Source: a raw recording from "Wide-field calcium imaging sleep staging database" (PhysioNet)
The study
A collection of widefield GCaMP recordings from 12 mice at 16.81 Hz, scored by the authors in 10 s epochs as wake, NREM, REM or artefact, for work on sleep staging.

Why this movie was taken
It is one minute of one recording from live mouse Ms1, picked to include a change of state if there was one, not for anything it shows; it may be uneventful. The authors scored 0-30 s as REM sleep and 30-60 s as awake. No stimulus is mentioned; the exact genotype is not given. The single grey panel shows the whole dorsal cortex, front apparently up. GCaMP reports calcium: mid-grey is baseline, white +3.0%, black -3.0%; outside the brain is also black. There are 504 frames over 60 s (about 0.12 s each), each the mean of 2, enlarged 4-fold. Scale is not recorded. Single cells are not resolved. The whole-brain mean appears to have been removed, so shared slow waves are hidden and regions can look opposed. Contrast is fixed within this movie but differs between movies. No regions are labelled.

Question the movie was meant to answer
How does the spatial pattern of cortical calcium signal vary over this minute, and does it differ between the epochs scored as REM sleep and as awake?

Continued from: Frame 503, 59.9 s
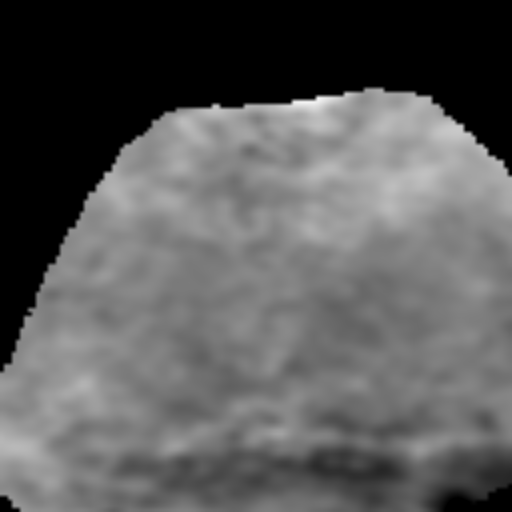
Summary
Cortical neurons carry GCaMP, so each region reports pooled calcium driven by thalamic, callosal and arousal inputs. With the brain-wide mean removed, only relative activity shows. In scored REM (0-30 s), anterior cortex, probably motor, was relatively low, most deeply in one hemisphere, while medial-posterior cortex, probably retrosplenial and visual, was near or above baseline. One clear episode stood out: a bilateral medial rise peaking near 12.5 s, followed half a second later by lateral posterior cortex, which decayed over several seconds. Smaller fluctuations showed no steady rhythm. The brain stayed still, as expected of REM atonia.

The scored boundary at 30 s brought no change. From 33.3 s the sinus regions and anterior cortex shifted abruptly, and by 34.7 s the brain was probably moving beneath its vessels. Jerks continued to 37.0 s, recurred at 41.6-43.7 and 54.2-54.5 s, with smaller twitches near 48-49, 51-53, 55.5 and 58.0 s. Meanwhile the cortex moved gradually away from its REM pattern: frontal cortex rose and posterior-medial cortex sank from about 37 s, the anterior low faded between 43.8 and 47.8 s, and anterior cortex rose on both sides from 56.3 s.

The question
Yes, with reservations about cause. REM frames (0.0, 12.8, 28-29 s) show an anterior low with medial-posterior cortex relatively higher. Until 33 s the pattern was almost identical to late REM. The first quiet wake (37.7-41.3 s) kept a sharply bounded anterior low, but frontal cortex ahead of it was already above baseline and posterior-medial cortex below. Late wake (50.5-53.0, 57.4-59.9 s) was roughly the inverse of REM. Other mouse imaging found the same contrast, with motor cortex most active in wake and retrosplenial cortex in REM [PMC9653484], and recordings of two other mice in REM show a similar bilateral anterior-low, posterior-high pattern. Against a purely neuronal reading, the compact patch also darkens during brain movement in other recordings of this mouse. Blood volume falls as arterioles constrict within seconds of waking from REM [PMC7758068]. Frames near 34-37, 42.0 and 54.4 s are dominated by probable motion. Mean removal and a lasting position change remain alternatives, and a single transition cannot tie the difference to state.

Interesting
1. Medial cortex rose on both sides near 12.5 s and lateral posterior cortex followed about half a second later. This resembles the REM activation known to spread from retrosplenial cortex, more often in phasic REM [PMC9653484], and could be driven by hippocampal-subicular or thalamic input. Confidence is moderate for the event and its order, low for its cause. Haemodynamic correction with facial video and hippocampal recording would test it.

2. The wake pattern emerged gradually from about 37 s, some 4 s after the first movement, and was not complete until 47-58 s. Cortical regions may change balance more slowly than behaviour, perhaps as noradrenergic tone recovers, or falling blood volume and a slowly settling brain may set the pace. Confidence is low for the cause, because the sinus margin drifted too. Many motion-corrected transitions, aligned to EMG onset with a noradrenaline sensor, reflectance imaging and the mean restored, would test it.

3. Sinus edges shifted within about 0.1 s, then the posterior margin settled over about 3 s after 37.0 s. Muscle contraction may displace the brain through venous pressure, with venous volume recovering slowly. I am fairly sure of displacement, since the same edges and V-shaped anterior low recur in another recording of this mouse, less of its cause. Abdominal EMG with calcium-independent reflectance imaging would separate motion from blood volume.

